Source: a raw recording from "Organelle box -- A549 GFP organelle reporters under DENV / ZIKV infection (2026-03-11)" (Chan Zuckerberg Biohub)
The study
Live A549 human lung adenocarcinoma cells, each well carrying one GFP-tagged organelle marker, were imaged in 3D every 6 h on a spinning-disk confocal in two uninfected wells, a Dengue-virus well and a Zika-virus well. The collection allows organelle reporters and cell shape to be compared across these conditions.

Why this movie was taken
It is one of 9 Zika-well fields (well D1) with this marker; Dengue (C1) and uninfected (A1, B1) fields share the layout and fixed contrast. Left: GFP-tagged MAP1LC3B, an autophagosome marker, as a maximum projection that may not span the whole cell depth (gamma 0.7; brightest parts can saturate). Right: label-free phase of the same field, one plane, reconstructed from brightfield. Scale 0.353 µm per pixel. Only 4 frames: 0, 6, 12 and 18 h after the first; filming began a few hours after virus addition, dose not given. No channel shows which cells are infected. Cells can move, divide or detach unseen between frames. Bleaching, drift and focus are uncorrected. Fields of one well may overlap and are not independent replicates. It was not chosen for what it shows and may be uneventful.

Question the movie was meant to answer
Does the amount or distribution of the MAP1LC3B signal, or the cells' number, shape or position, change over 18 h in the virus-exposed well, and if so, how?

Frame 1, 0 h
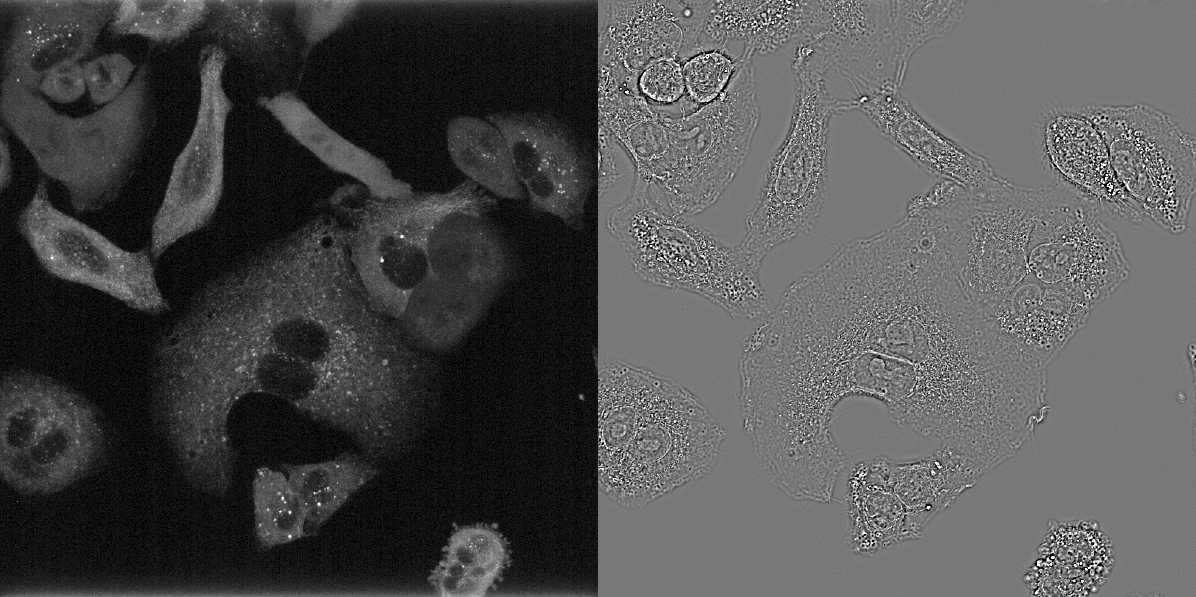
These A549 lung carcinoma cells carry GFP-tagged MAP1LC3B, which normally shuttles between two pools. Soluble LC3 spreads through cytosol and nucleus; when autophagy starts, it is joined to phosphatidylethanolamine on growing autophagosome membranes and appears as puncta, which fade as autophagosomes fuse with lysosomes. Puncta therefore report a balance between formation and clearance, not flux. Zika replicates on remodelled ER, and in other cell types it has been reported to raise LC3 puncta [PMC5977252] while its protease cuts the ER-phagy receptor FAM134B [PMC6971992]. The experiment asks whether LC3 or cell shape shifts over 18 h of exposure.

At this first time point, a few hours after virus addition, the cells cover about 60% of the field and differ widely. A huge, flat, apparently binucleate cell holds many fine puncta, densest around its dark nuclei, where autophagosomes commonly gather with lysosomes. A neighbour has a few large, bright foci beside its nucleus, and two small adjoining cells below carry several more. The narrow spindle cell reaching the giant cell's upper tip is instead almost uniformly diffuse, even across its nucleus, so little of its LC3 seems membrane-bound. A second, taller spindle cell beside it has only faint puncta. Most cells are spread and attached; one is rounded and blebbing, probably stressed or dying, and two adjoining round cells may be recent daughters. Infection status is unknown, so this mix may simply be basal autophagy and uneven reporter expression.

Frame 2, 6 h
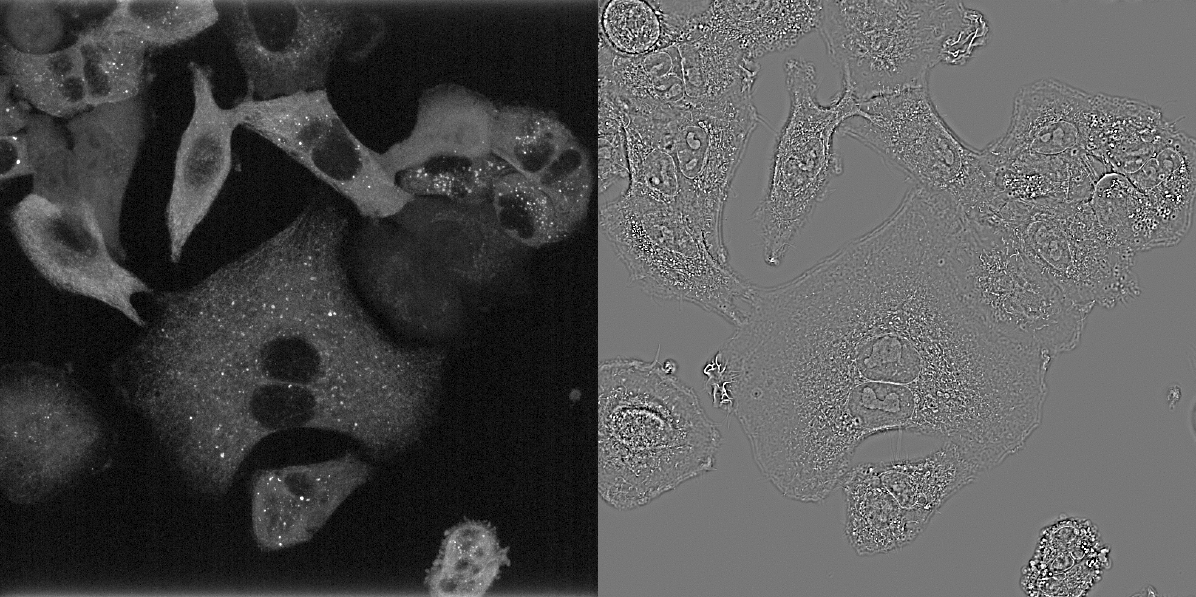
The cells are mainly migrating and spreading, while LC3 is redistributing differently from cell to cell. In the giant binucleate cell, bright puncta are about as numerous as before and still densest near the nuclei, but slightly less crowded there, and the brightest spots have become brighter. Autophagosomes may have dispersed along microtubules, fused or turned over, though a shift in the sampled depth could also contribute.

The narrow diffuse cell has not switched to puncta; it has moved. A cell with the same nucleus-filling, punctum-poor LC3 and similar brightness now lies beside the right-hand cluster, while the giant cell's former neighbour, recognisable by its dark notched nucleus, has probably taken its place. The taller spindle cell keeps its position. The right-hand cluster now contains several puncta-rich cells, with the puncta gathered beside or in the hollow of an indented nucleus, by arrival, division or new autophagosome accumulation.

The two round cells have gone, and a spread pair sharing a straight border lies where they were, consistent with daughters respreading. Another cell nearby has rounded, its LC3 smooth and free of a dark nucleus, so it may be in mitosis. The blebbing cell persists. Nothing here yet indicates a uniform response to virus.

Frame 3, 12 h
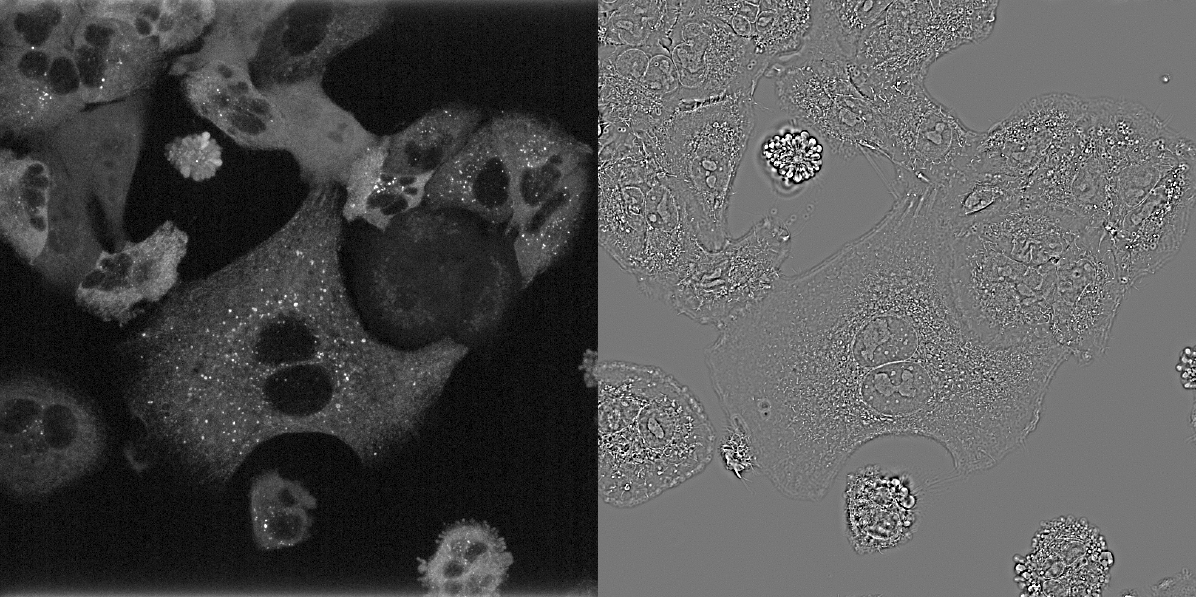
Some cells are now contracting, and at least one is probably dying. The taller spindle cell is no longer in the gap. A much smaller, densely blebbing body lies there, most likely that cell rounded up, though a detached cell drifting in could look the same. The narrow diffuse cell is a different one: it, or a cell like it, is intact and spread above the giant cell's upper tip, its LC3 still smooth and filling the nucleus. The two small cells below the giant one have drawn into a compact, blebbing mass, and the tapered cell on the left, or its replacement, is compact and ruffled.

More cells contain several rounded, LC3-poor areas. In the group at upper left, phase shows nuclear outlines and nucleoli in the same places, so most of these are separate or lobed nuclei. Elsewhere, including the bright cell at the giant cell's tip, the smaller compartments have no clear nuclear outline, and phase shows no obvious clear vacuoles. In other work, Zika replication vesicles cluster on one side of the nucleus in A549 cells [PMC13288479], and Zika can cause ER-derived vacuolation [PMC6971992]; either could exclude cytosolic LC3. Lobed nuclei beside granular cytoplasm also occur in uninfected fields, so that arrangement alone does not mark infection.

The giant cell stays spread while its bright puncta nearly double, many near its nuclei, consistent with more autophagosome formation or slower clearance.

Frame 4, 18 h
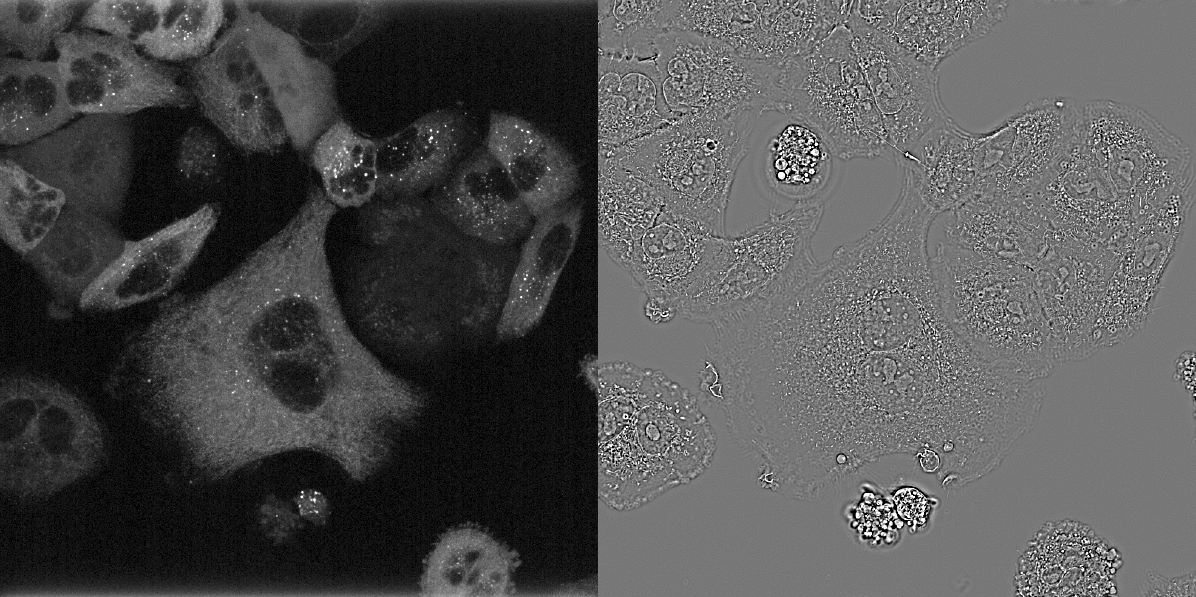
The giant cell has lost most of its bright LC3 puncta while its diffuse LC3 looks about half again as strong, reversing the 12 h rise. Autophagosomes may have been cleared faster than they formed, with ATG4 or new synthesis supplying soluble LC3. However, its LC3 fades well inside the edge seen in phase and hazes over the nuclei, so the projection probably sampled a different depth and missed some puncta. Other cells keep bright puncta, so there is no field-wide loss.

Death has advanced in two places. The blebbing body in the gap has lost about four fifths of its LC3 signal and gained a smooth surrounding halo, consistent with a leaky membrane, though a body lifting out of focus would also dim. The contracted pair below the giant cell is replaced by two separate vesicular bodies, one dim and one still holding bright LC3 foci; these are probably the two cells dying at different stages, or fragments of them.

The compact, ruffled cell on the left is now elongated and attached, so its contraction was probably not death. At the giant cell's upper tip, the bright cell with several LC3-poor compartments has rounded and its puncta remain bright. Phase shows granular material there, not clear vacuoles, so vacuolation is only one reading beside a lobed or fragmented nucleus. Without infection labels, none of this can be assigned to Zika.

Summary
A549 cells keep GFP-tagged MAP1LC3B in a diffuse pool and in autophagosome puncta, whose number depends on formation and lysosomal clearance. Here that balance differed between neighbouring cells. The giant, apparently binucleate cell held similar numbers of bright puncta at 0 and 6 h, always densest near its nuclei, nearly twice as many at 12 h, and few at 18 h, when its diffuse signal was about half again as strong; a changed sampling depth may explain part of this. The right-hand cluster gained puncta-rich cells by 6 h and kept bright puncta to 18 h. A cell with smooth LC3 filling even its nucleus was seen at every time, probably the same one moving, and never became punctate.

Most cells stayed attached, migrating and changing shape. A blebbing body replaced the taller spindle cell in the gap at 12 h; by 18 h it was haloed and LC3-dim. Two small cells below the giant one contracted together at 12 h and were two vesicular bodies at 18 h. Rounded daughters at 0 h had probably respread by 6 h.

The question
The movie answers this partly. Mean LC3 signal over the field rose by about a quarter from 0 to 6 h, as cells covered more area, then stayed level; brightness within cell areas changed little. LC3 distribution changed, but not in one direction: bright puncta in the giant cell rose at 12 h and fell at 18 h, while the right-hand cluster stayed punctate. At one fixed threshold, this field was not more densely punctate than three uninfected fields. Cell cover rose only from about 62 to 71%, against 34 to 62, 63 to 89 and 61 to 95% in those fields; another Zika field went from 62 to 82% and a Dengue field from 66 to 76%. Slower growth or more loss under virus would fit, but with few fields, one well each and different starting layouts this is only suggestive. Probable deaths are supported by the 12 and 18 h frames; net cell number is unclear because entry, exit and division cannot be separated. None of this can be assigned to Zika without infection labels. Six-hour gaps limit cell identity, and uncorrected focus limits the puncta comparison.

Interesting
1. Several cells surround multiple rounded LC3-poor compartments, clearest at 12 and 18 h. Many match nuclear outlines and nucleoli in phase, and lobed nuclei also occur in uninfected fields. A few cells have smaller compartments without a clear nuclear outline, and similar cells appear in the other Zika field and the Dengue field examined. They could be viral replication regions, vacuoles or fragmented nuclei. I am confident they exclude LC3 but not of their identity. A DNA stain with ER and Zika NS3 or envelope labels would separate these options.

2. The giant cell's bright puncta rose, then fell, out of step with its neighbours. This could be a wave of autophagy followed by clearance, or a missed focal layer. Confidence is low. Full-depth imaging every few minutes, with tandem mCherry-GFP-LC3 and bafilomycin, would test it.

3. A blebbing cell, probably the same one, stayed in place with retained LC3 for all 18 h, whereas the two small cells below the giant one went from attached at 6 h to vesicular bodies at 18 h. Blebbing here may reflect sustained cortical contractility rather than imminent death. Confidence is moderate. Caspase-3/7 and membrane-leak dyes, plus ROCK inhibition, would test this.

